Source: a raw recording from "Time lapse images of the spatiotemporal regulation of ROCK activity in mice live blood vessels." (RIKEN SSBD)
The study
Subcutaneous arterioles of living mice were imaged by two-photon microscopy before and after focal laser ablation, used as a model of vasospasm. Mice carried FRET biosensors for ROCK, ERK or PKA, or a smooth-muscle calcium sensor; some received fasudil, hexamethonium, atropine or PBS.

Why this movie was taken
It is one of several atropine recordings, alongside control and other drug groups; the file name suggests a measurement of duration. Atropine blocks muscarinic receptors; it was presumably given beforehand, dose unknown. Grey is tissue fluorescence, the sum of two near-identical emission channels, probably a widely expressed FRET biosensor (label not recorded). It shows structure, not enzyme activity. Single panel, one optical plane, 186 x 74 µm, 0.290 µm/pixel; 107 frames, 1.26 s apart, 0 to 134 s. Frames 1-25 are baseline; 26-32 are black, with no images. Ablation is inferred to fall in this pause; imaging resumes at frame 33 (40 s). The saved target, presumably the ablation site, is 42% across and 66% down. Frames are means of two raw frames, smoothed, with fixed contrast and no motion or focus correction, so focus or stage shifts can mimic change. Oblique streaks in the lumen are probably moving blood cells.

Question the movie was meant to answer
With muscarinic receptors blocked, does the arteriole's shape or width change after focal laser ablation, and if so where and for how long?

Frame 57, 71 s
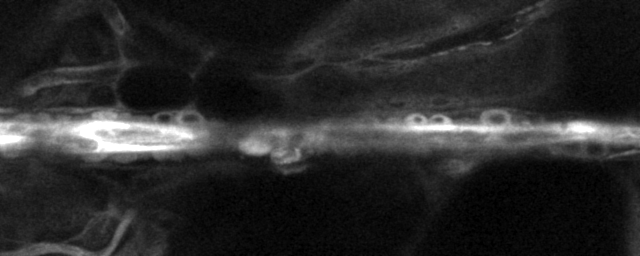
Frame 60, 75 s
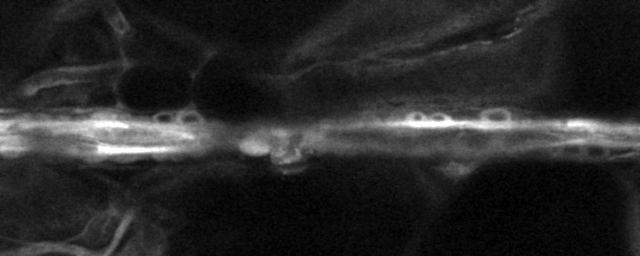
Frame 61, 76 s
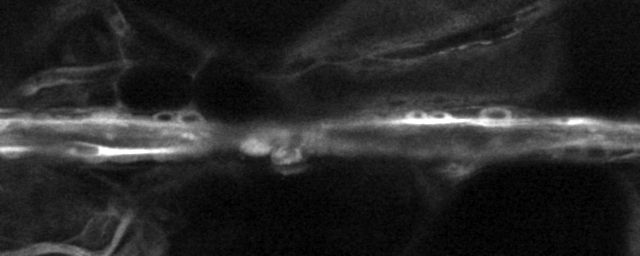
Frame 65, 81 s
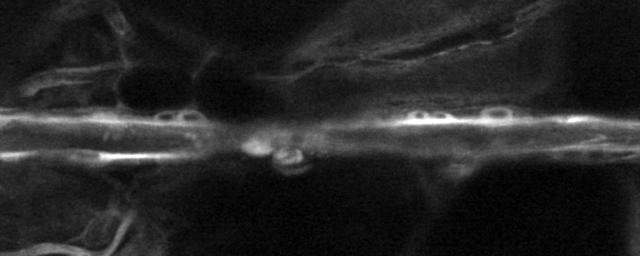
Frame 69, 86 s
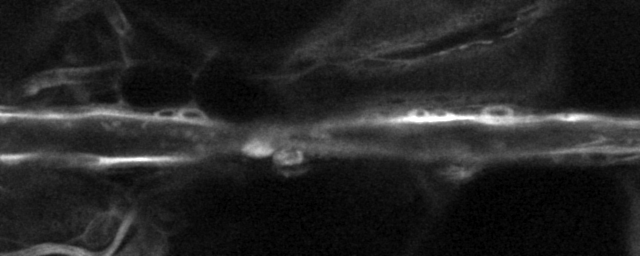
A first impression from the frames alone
Both sides start to reopen within the same one or two frames, as a step, while the injured middle stays closed. Seen: the walls hardly move up to about 73 s. At 75-76 s the far walls separate from about 4 to 6.5-7 µm and the left lining also springs apart, with no channel visible through the middle. Earlier notes describe stepwise yielding but do not explain why the two sides yield together. Inference: slow decay of muscle force in each cell should give a gradual, locally timed opening. A synchronous step suggests a shared trigger, such as pressure exceeding a critical opening level, flow returning above or below the plane, or a coupled fall in calcium or membrane potential. It is established that small vessels can close and reopen at a critical pressure. A small plane shift could exaggerate the step.

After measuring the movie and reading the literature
Clamped arteriole starts reopening on both sides together
After a laser injury clamped a small skin artery, the narrowed stretches on both sides of the wound began to reopen within the same 1.3-second frame in this recording, but what triggered it was not measured and the exact pattern was not repeated in five other recordings.

The cause is untested: no pressure, calcium or feeding vessel was recorded. What is seen is this. After laser injury under atropine, the arteriole stayed narrowed for about half a minute of imaging. Then both flanks began to open in the same frame, in one event of one movie. On the left the walls were 5.2-5.8 µm apart through frame 59, then 6.7 and 8.1 µm at 60 and 61; on the far right no pair of walls could be resolved until frame 60, then 4.6 and 5.8 µm. Surrounding tissue was normal at those frames, so a stage or focus jump is unlikely. Averaging of two raw frames hides any order within the 1.26-s frame but cannot produce a lasting opening.

The step is partial. The fastest two frames hold 42% and 52% of the opening on the left and right; 90% takes until frames 69 and 68. The left later yields again without the right. The injured middle stays hazy, but its right border steps too, so an out-of-plane channel may exist.

The full pattern repeats in 0 of 5 other movies. An abrupt left opening appears in 3 of 3 other atropine movies, with 62-72% of the change in two frames. The two sides behave differently each time. In 3c both open together, but so does the middle, and the tissue moved at that moment. In 7e the right starts a frame before the left and opens slowly. In 4c the right collapses as the left opens, then reopens 7-8 frames later; by one measure its change starts two frames before the left. The one hexamethonium vessel opens slower on both sides but nearly together; it cannot show a drug effect. The control was spoiled by motion.

My inference, at 55%, is that returning blood pressure opened the flanks. Slow round cells in newly opened left segments (2a, 4c, 7e) and the opposite movement in 4c favour this. The order of events in 4c and 7e, and the unshared later steps in 2a, weaken it. Coupled muscle relaxation remains possible; near-uniform calcium and wall motion is published for mouse arterioles. A true opening threshold cannot be told from release of an upstream spasm.

Threshold-like closing and reopening is established physiology (PMC12941644); what is left as new is one imaged two-sided event. The source paper was not found. Fast volumes with smooth-muscle calcium and upstream flow would decide: pressure predicts upstream flow first, relaxation predicts a calcium fall before the walls move.

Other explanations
1. Upstream spasm releases and readmits pressure with no local threshold: the other form of the best explanation, 35% of its 55%; not distinguishable here.
2. Coupled fall in smooth-muscle voltage or calcium, 25%. For: shared onset in 2a, near-synchronous slower onset in hexamethonium 4b; near-uniform calcium and wall motion is published (PMC4188025). Against: opposite response in 4c, different speeds in 7e, left-only later steps in 2a. Not excluded.
3. Two independent local openings coinciding by chance, 15%. Against: onsets within about two frames also in 3c, 7e and hexamethonium 4b. For: later steps in 2a are not shared.
4. Focus or stage jump, 5% in 2a: background normal at frames 60-61. A real concern in 3c. Small depth motion of the vessel alone is not excluded.

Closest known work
Nearest opened: PMC12941644 (passages), a review of critical closing pressure: below a threshold, muscle tension snaps an arteriole shut and reopening needs pressure above it, citing Burton and Nichol 1951 (not opened). Same: valve-like threshold. Differs: theory and whole-bed flow. What is left as new is only the imaged event: a shared first step on both flanks of a focal injury, in one movie.
PMC4188025 (opened, passages): near-uniform calcium and synchronous wall motion in mouse ear arterioles in vivo; supports the muscle rival. Differs: open, oscillating vessels, no injury.
PMC6169741 (search result only): conducted constriction through smooth-muscle gap junctions in isolated arteries.
PMC9481242 (search result only): optogenetic arteriole constriction in mouse brain; reopening kinetics not checked.
Searches 24, 26, 33, 34 gave no imaged abrupt two-sided reopening.

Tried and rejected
Focus or stage jump: rejected for 2a frames 60-61, positive control at frame 46; not rejected for 3c frames 86-88. RMS spread and outer width: unreliable where one wall is dim (x50, x410-500), replaced by ridge separation, lumen darkening and a projection metric. Mixing test for a sub-frame step: not specific. Lumen-darkening fractions on the right of 4c: meaningless because that side was open before. My earlier claims that the left opens within 1-3 frames and that hexamethonium clearly differs in darkening speed were too strong: 2a takes to frame 69 for 90%, and hexamethonium single-frame darkening (0.11-0.45) overlaps 2a's (0.18-0.45); only the projection metric is lower. Streak flow direction has weak coherence on the right. Raw unaveraged frames unavailable.

